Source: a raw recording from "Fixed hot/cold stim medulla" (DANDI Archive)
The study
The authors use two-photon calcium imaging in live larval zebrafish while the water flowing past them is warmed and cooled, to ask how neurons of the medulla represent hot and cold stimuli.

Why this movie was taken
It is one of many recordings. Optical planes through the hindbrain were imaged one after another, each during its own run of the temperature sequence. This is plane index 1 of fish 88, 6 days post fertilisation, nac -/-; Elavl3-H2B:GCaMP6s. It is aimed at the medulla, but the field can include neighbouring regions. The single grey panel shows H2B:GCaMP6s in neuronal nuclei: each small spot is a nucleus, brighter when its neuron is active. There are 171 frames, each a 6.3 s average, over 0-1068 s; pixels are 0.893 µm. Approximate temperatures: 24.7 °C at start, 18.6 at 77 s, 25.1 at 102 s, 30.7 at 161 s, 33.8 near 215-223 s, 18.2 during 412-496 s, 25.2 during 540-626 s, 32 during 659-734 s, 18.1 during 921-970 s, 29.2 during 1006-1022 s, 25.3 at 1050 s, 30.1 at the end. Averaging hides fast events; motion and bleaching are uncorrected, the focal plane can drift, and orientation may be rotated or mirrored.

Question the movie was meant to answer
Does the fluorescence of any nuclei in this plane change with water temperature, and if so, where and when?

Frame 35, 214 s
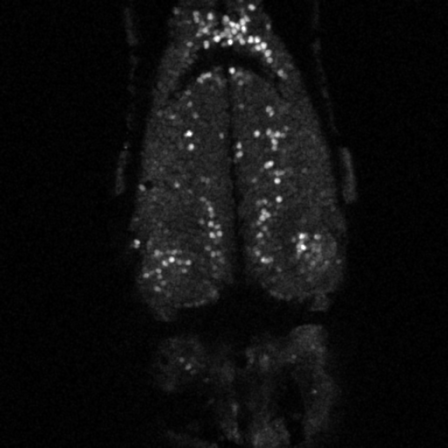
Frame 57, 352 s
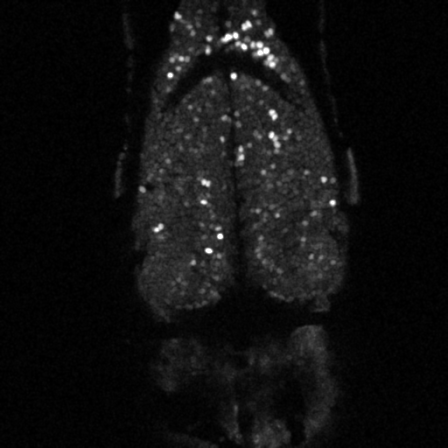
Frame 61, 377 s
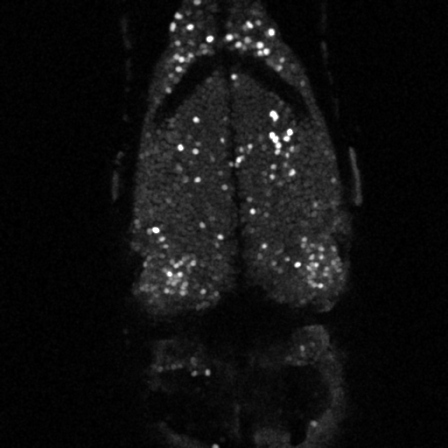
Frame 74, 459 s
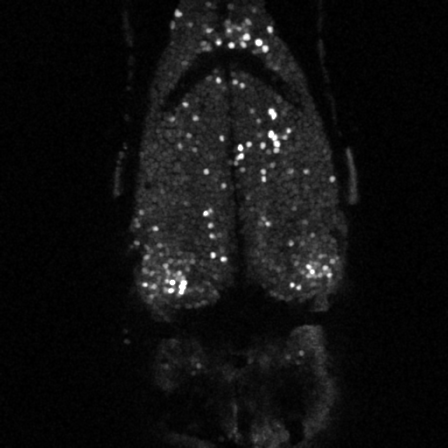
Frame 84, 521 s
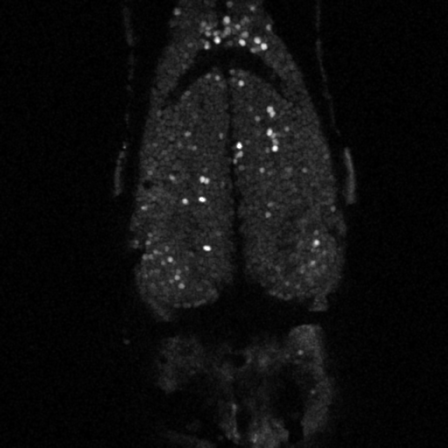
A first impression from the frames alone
A thin band of neurons lining the inner arch rim appears in hot water and persists through the first hot plateau. A crescent of packed nuclei, clearest on the hole side, is bright at 214, 239, 270, 302 and 333 s, fades by 352-364 s as water cools, and returns at 666, 697 and 729 s. It shrinks to one or two nuclei by 735-792 s. It is weak near 30 °C at 151 and 1062-1068 s although the arch is only moderately different. Unlike the rostral-lateral clusters, it outlasts their fade on the first plateau, so it could carry sustained heat above about 31 °C. It also strengthens in the smeared frames (270, 729 s), so motor drive may add. The notes do not separate this band from the caudal group outside the arch.

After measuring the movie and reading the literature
Hot-water band is mostly focus drift
Most of the neuron band that seems to appear in hot water simply drifted into focus; only one of nine bright rim spots, a patch of two or three cells, more than doubled in heat at matched depth, in one fish, and the same patch also fired in cold water in a second recording.

What could not be tested comes first: the tail was not recorded, no second fish shows this plane, and the main movie has no 18 °C frames at the depth of the hot ones. Cause is therefore inferred.

The first reader saw a crescent of nuclei along the inner edge of the neuropil arch that lights up in hot water and outlasts other clusters. It is there at the stated frames, but most of its coming and going is not neural. The plane shifts with temperature: the arch, a passive landmark, is about 155 px wide at 352-400 s, about 100 px on the hot plateaus and 56-75 px in some 25-29 °C periods. The rim is brightest in narrow-arch planes even at 25 °C. The loss at 735 s follows a jump of plane between two frames. A single uncorrected plane, averaged over 6.3 s, can thus produce the band.

Matching frames by the texture of nuclei, 1 of 9 rim spots more than doubled in heat. This left patch, two or three unresolved nuclei, rose from 1.37 to 3.23; the same patch rose from 1.51 to 3.64 in the neighbouring recording z0 of the same fish. It was raised on 4 of 4 hot plateaus. Averaging and residual depth mismatch (0.77 against 0.84) may inflate it, but neighbouring spots did not follow.

Several measurements speak against a sustained heat code. In z0 the patch reached 3.81 and 4.85 at 21.7 and 18.7 °C, in one smeared frame and one of widespread activity, and 5.00 at 29.8 °C, so a 31 °C threshold fails. It weakened on the second plateau in the main movie. The contrast with fading rostral clusters holds on plateau 1 but not on plateau 2 of z0.

The movement reading is also incomplete. Above 31 °C the patch rose by over 20% at or just after 10 of 13 flagged frames, but below 28 °C only 3 of 24 flags, all in z0, took it above 2.5. The flags are brightness jumps, partly neural, often off-plane and not independent, and the proxy adds 0.07 and 0.01 to R2 beyond heat.

I commit to this: the band is mainly depth; inside it one patch is heat-biased in one fish, not heat-specific, perhaps joining arousal or movement. The site may be near the vagal or area postrema region, unregistered. The nearest paper opened, PMC13583002, shows nutrient responses there, not temperature. The record reports no such result, ten searches found no source paper, and two closer heat papers could not be opened. Interest is low. Tail tracking with axial correction in more fish would decide.

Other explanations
Movement or arousal alone, more frequent in heat: fits the cold peaks in z0, hot peaks and decays; weakened by the raised level between flagged frames and 0 of 16 cool flags in z1. Bouts shorter than 6.3 s could be missed. ~25%.
Heat and cold (or temperature change) excitation without movement: the z0 cold peaks occur during the first cooling, frame 13 without obvious smear; but later 18 °C periods in z0 show no such peak. ~15%.
Depth alone: explains the band outline; unlikely for the left patch, since texture-matched 25 °C frames stay low in both runs and neighbours do not rise. Residual mismatch remains (0.77 warm, 0.84 hot). ~7%.
Pure sustained heat code above 31 °C, as first written: contradicted by z0 cold firing and by z0 firing at 28-30 °C. ~3%.
Global indicator change with temperature: rejected; signals are divided by tissue, median lobe log2 change is -0.02.

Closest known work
PMC13583002 (opened, passages only) is the nearest opened: area postrema and dorsal vagal complex respond to gut or portal glucose in larval zebrafish, with motor regressors. Same: larval medulla calcium imaging, possibly the same region (my unregistered inference). Different: nutrients, not temperature. Left as new: only that one patch by the arch is heat-biased in one fish.
PMC6134141 (opened, no passage matched; abstract read): hindbrain activity during swimming with tail tracking; visual motion, not temperature.
PMC12393609 (not opened; search text only): sensory overload and movement.
PMC5985529 and PMC6763370 (heat-imaging leads from memory; not in the open collection): untested, and likely closer than anything I could open. Heat- and cold-modulated larval hindbrain neurons are established knowledge from memory.

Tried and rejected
Whole-rim mean and bright-peak counts as heat measures: follow arch width, not temperature.
Arch width as the only depth guide: replaced by nuclear texture matching.
Second reference plane (frames 28, 29, 31) for the right rim: one right cell 2.3-3.9 at 29-30.5 °C against 1.4-2.6 at 25 °C, modest and overlapping.
Frame-oddness and skin-line motion indices: dominated by slow plane drift.
Movement proxy with 12, 20, 30 s kernels: little added over heat; within hot frames R2 0.36-0.43 in z1 but 0.01-0.10 in z0.
31 °C threshold: not kept; z0 reached 5.00 at 29.8 °C and 3.52 at 29.7 °C.
'Outlasts the rostral cluster' as a general rule: holds on plateau 1 in both runs; on plateau 2 the z0 right rostral cluster does not fade (2.63 to 2.79).
Rim in z3 and fish 91: planes not comparable.

